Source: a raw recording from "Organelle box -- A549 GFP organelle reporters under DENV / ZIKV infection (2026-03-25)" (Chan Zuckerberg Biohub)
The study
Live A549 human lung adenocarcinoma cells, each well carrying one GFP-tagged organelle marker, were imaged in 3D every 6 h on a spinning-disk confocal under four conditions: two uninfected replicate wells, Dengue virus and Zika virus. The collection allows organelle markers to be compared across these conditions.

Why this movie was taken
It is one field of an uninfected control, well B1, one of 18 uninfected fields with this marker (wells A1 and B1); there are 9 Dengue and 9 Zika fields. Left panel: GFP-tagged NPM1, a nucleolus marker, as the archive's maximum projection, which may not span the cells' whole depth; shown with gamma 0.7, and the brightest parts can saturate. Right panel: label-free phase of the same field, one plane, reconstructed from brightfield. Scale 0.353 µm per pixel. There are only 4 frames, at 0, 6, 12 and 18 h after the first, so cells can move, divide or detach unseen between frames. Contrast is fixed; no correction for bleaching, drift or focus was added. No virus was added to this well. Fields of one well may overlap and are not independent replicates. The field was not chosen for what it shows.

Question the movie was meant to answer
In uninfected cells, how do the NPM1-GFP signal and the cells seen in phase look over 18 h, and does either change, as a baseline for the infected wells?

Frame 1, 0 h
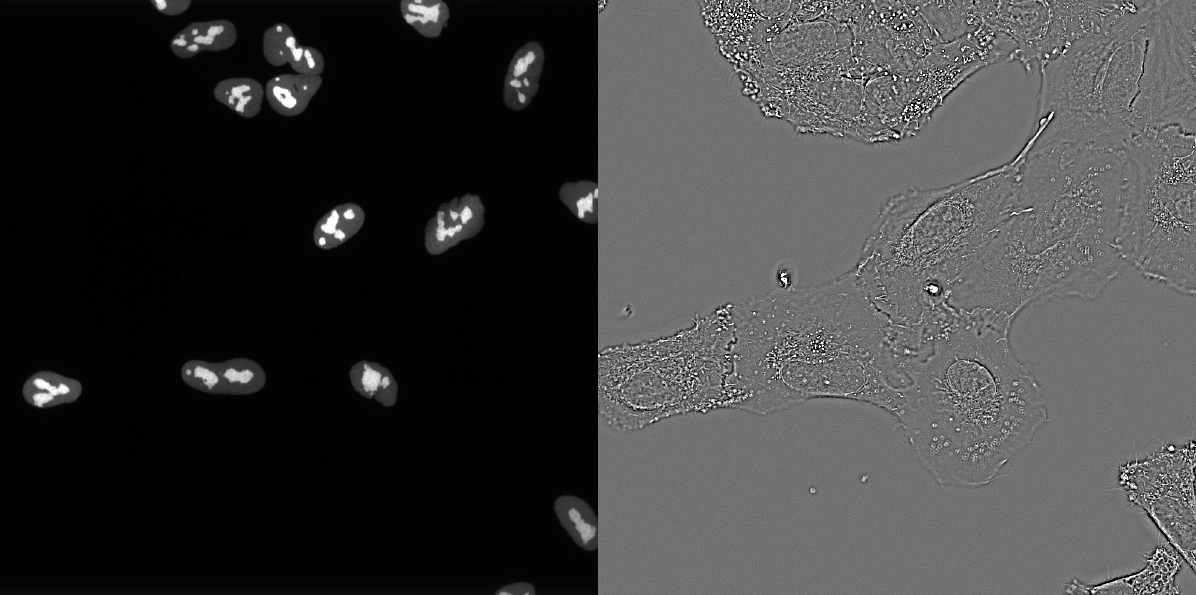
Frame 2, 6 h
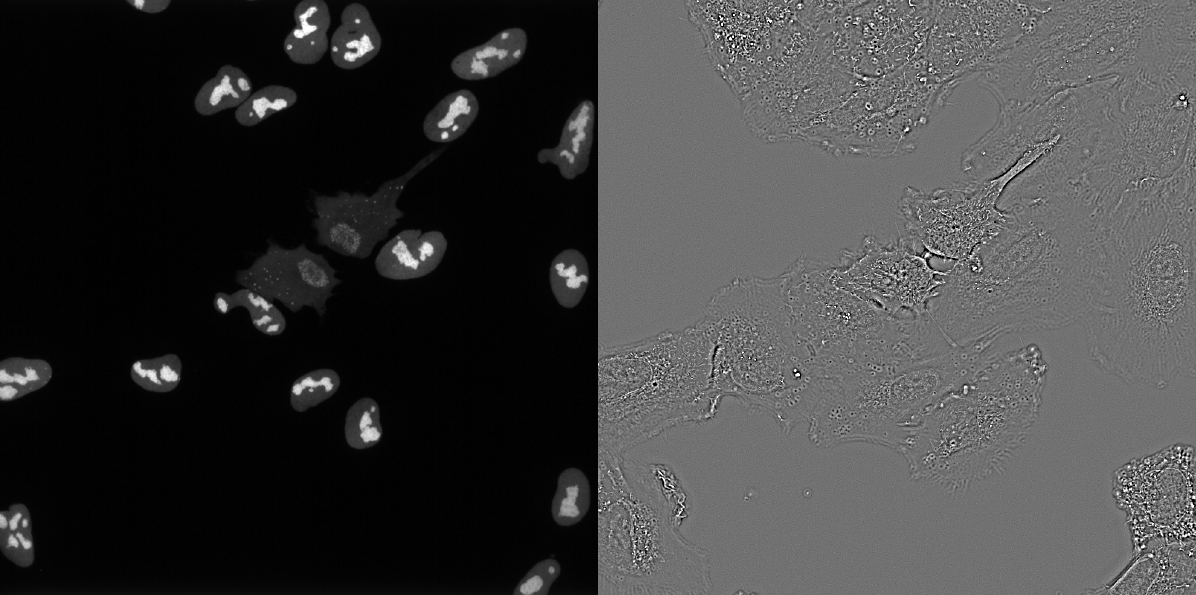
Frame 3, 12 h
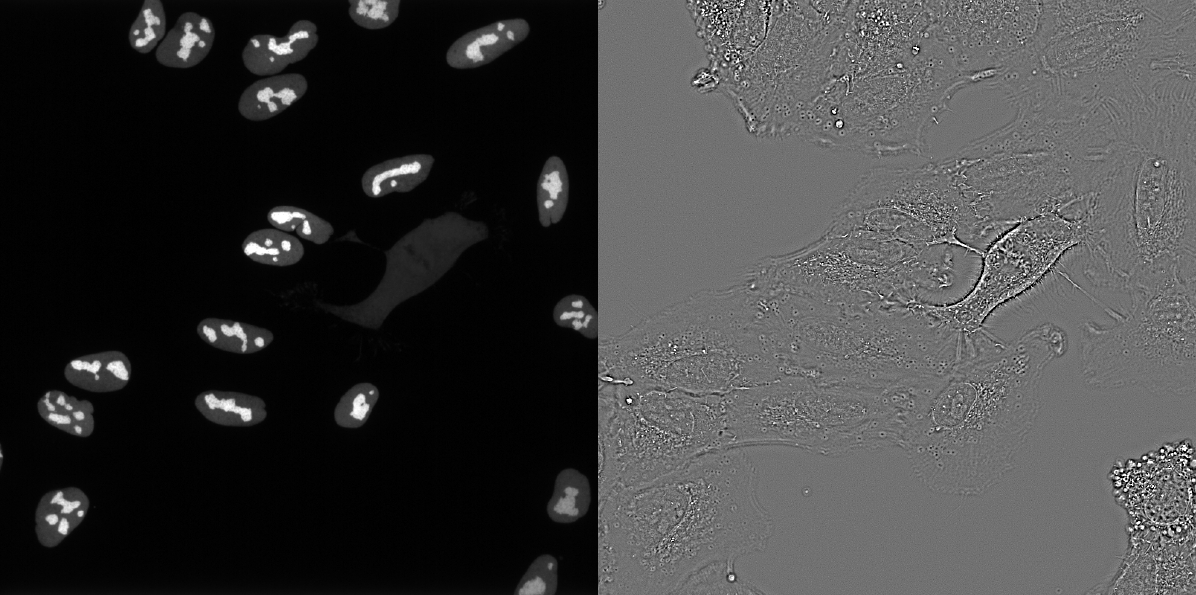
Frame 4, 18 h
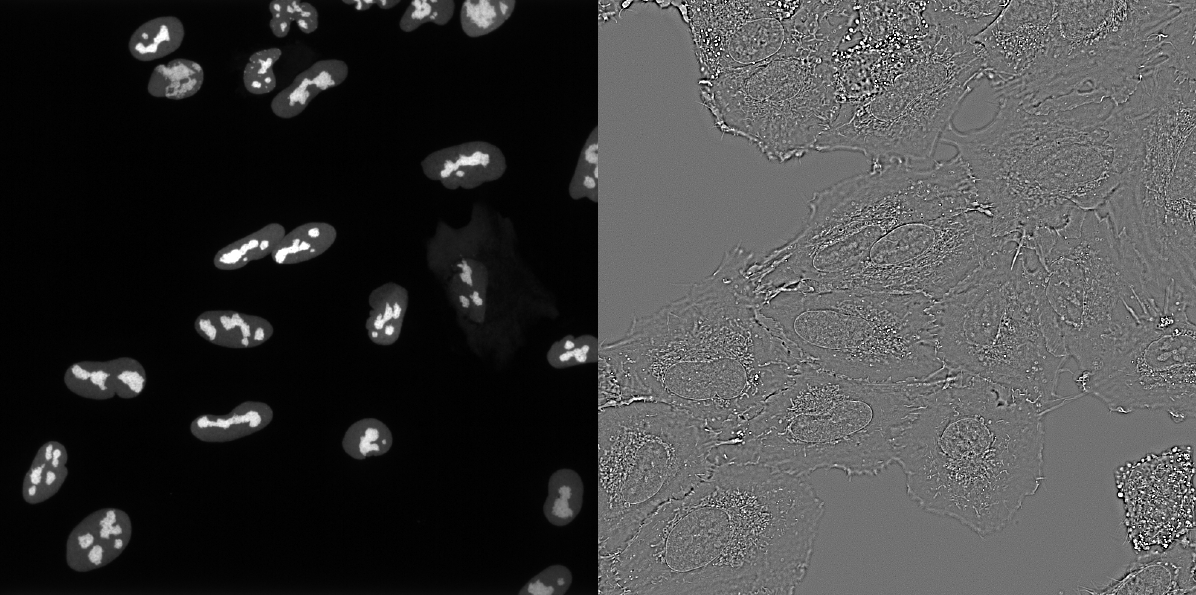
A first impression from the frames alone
Nucleoli have re-formed in a spread cell that still has low nuclear and substantial cytoplasmic NPM1. The frame shows a single ragged-edged nucleus with several dim nucleolar bodies. Its nucleoplasm is only modestly brighter than its cytoplasm and clearly dimmer than in other interphase nuclei. Late mitotic exit normally restores nuclear NPM1 at about the time nucleoli form. Here nucleolar condensation seems to run ahead of nuclear retention, and no similar-looking sister lies beside the cell. Inference: slippage from the 12 h mitosis into one nucleus, a leaky or ruptured envelope, or simply late telophase/early G1 with a slow importer.

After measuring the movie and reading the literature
Leaky-looking nucleus with mature nucleoli, uninfected cells
In an uninfected lung cancer culture, one spread cell has a full-sized nucleus with mature-sized nucleoli while some of its nucleolar protein NPM1 lies in the cytoplasm, a pattern that fits a leak in the nuclear wall better than slow recovery from cell division, although the wall itself was not imaged.

No marker here reports the nuclear envelope, and frames are 6 h apart, so a leak is inferred, not shown.

The first reader's observation is right. In one cell at 18 h the nucleoplasm is about half as bright as in mature neighbours, NPM1-GFP is visible in the cytoplasm (N/C about 2.8), and three bright nucleoli are present. Phase shows a single nucleus.

Is this just late mitotic exit? The dataset supplies examples of normal exit. All four telophase nuclei measured (two pairs) are small, 60-77 um2, with 12-18 um2 of fine-grained nucleolar signal. All four early-G1 nuclei (two pairs) are 111-168 um2 with 19-30 um2, and retain NPM1 better than the odd cell. The odd nucleus is 194 um2 with 42 um2 of nucleoli, like mature nuclei (42 and 57 um2). So it has interphase size and nucleoli but exit-like retention. Against this, nucleoplasm level and N/C overlap those of exit cells, nucleolar roughness separates nothing, and two G1 pairs are a thin reference. Slow import is therefore unlikely (about 15%), not refuted.

Slippage is not needed. Nuclear area is ordinary, and a second, normal nucleus without a 12 h precursor lies about 33 um away. It may be the sister, but the test of rarity went against leaning on it: 22 of 132 interior nuclei in the uninfected fields cannot be linked to the previous frame. Parentage stays open.

The pattern recurs: four clear cell-frames in three of four uninfected fields, of about 407 nucleus-frames, in both uninfected wells, plus one Dengue field. One Zika pair is ambiguous, since one of its nuclei is small with little nucleolar area and could be post-mitotic. Cells were picked by eye, so this is not a rate. The practical point is that cytoplasmic NPM1 with mature nucleoli occurs without virus; whether infection changes its frequency was not tested.

Best explanation, about 70%: the nuclear compartment is open, by rupture or incomplete sealing after mitosis, and soluble NPM1 leaves while nucleolar NPM1 stays. One nucleolus touches the nuclear margin with specks at its edge, suggestive only. A leaky cell in another field is followed 6 h later by an intact ruffled nucleus at the same place, but identity is unproven.

Maximum projection can blur overlapping cells and shift N/C by adding cytoplasm over the nucleus, and gamma distorts ratios. Values were linearised, and mature nuclei in the same projection do not show it, but the 3D stack would be needed to exclude overlap.

Spontaneous rupture is known in cultured cells (PMC4962089) and post-mitotic blebs precede it (PMC13761373). What is left as new is an NPM1-GFP example in A549.

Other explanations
1) Ordinary late telophase/early G1 with slow import, about 15%. For: mitosis near here at 12 h; nucleoplasm level and N/C overlap exit cells. Against: nuclear area 194 against 60-77 (telophase) and 111-168 (early G1), nucleolar area 42 against 12-30. 2) Slippage into one nucleus, without a leak, about 5%. For: one nucleus seen. Against: slippage alone does not explain cytoplasmic NPM1; nuclear area is ordinary, not doubled; an extra normal nucleus appeared nearby, though 22 of 132 interior nuclei are unlinked, so this is weak. Projected GFP sums (mitotic 336, odd 407, other 481) are not additive and cannot settle it. Slippage followed by a leak is not excluded. 3) Failed resealing at mitotic exit, not later rupture: within the best explanation, inseparable here. 4) Stress or degeneration moving NPM1, about 6%. Against: nucleoli remain bright, cell spread. 5) Two overlapping cells, or display/projection, about 4%. For: uneven cytoplasm; maximum projection. Against: one outline in phase; similar cells elsewhere.

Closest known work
Nearest opened: PMC4962089 (passages): spontaneous transient ruptures in wild-type HT cells (5-10%, recovery about 23 min), loss and return of a shuttling reporter; same kind of event, but not NPM1 or A549. PMC13761373 (passages): MEF nuclear blebs typically form within 12 h after mitosis and precede rupture; fits the timing, different cells, NLS-GFP. PMC10933478 (passages): rupture reporter screen in U2OS; no nucleolar finding in the passages read. PMC11123513 (passages): review of mitotic resealing and interphase repair; cites Vargas 2012 on transient rupture in human cancer cells (PMC3342953, not in the open collection). PMC8657813: abstract only. Left as new: only an NPM1-GFP example in A549 with nucleolar NPM1 retained; I found none in the nine-odd searches made, which match titles and abstracts only.

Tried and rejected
Percentile nucleoplasm values failed in nuclei filled by nucleoli, and one DENV_6 box fell on a nucleolus (0.424, inflating that N/C to 15.8; 5.7). Half-way contours merged with cytoplasm or neighbours in A1 field 2 (581, 620 um2) and DENV_6, so those nuclear areas, and the A1 field 2 body areas, were not used. Nucleolar edge roughness did not separate classes. GFP totals rejected because maximum projections do not add. Linking made an implausible 135-px match where touching nuclei were merged. The rarity test for the putative sister came out against it (22 of 132). Infected-against-uninfected frequency was not tested. The DENV_6 leaky cell was not followed into the 12 h mitotic cell, about 65 um away.

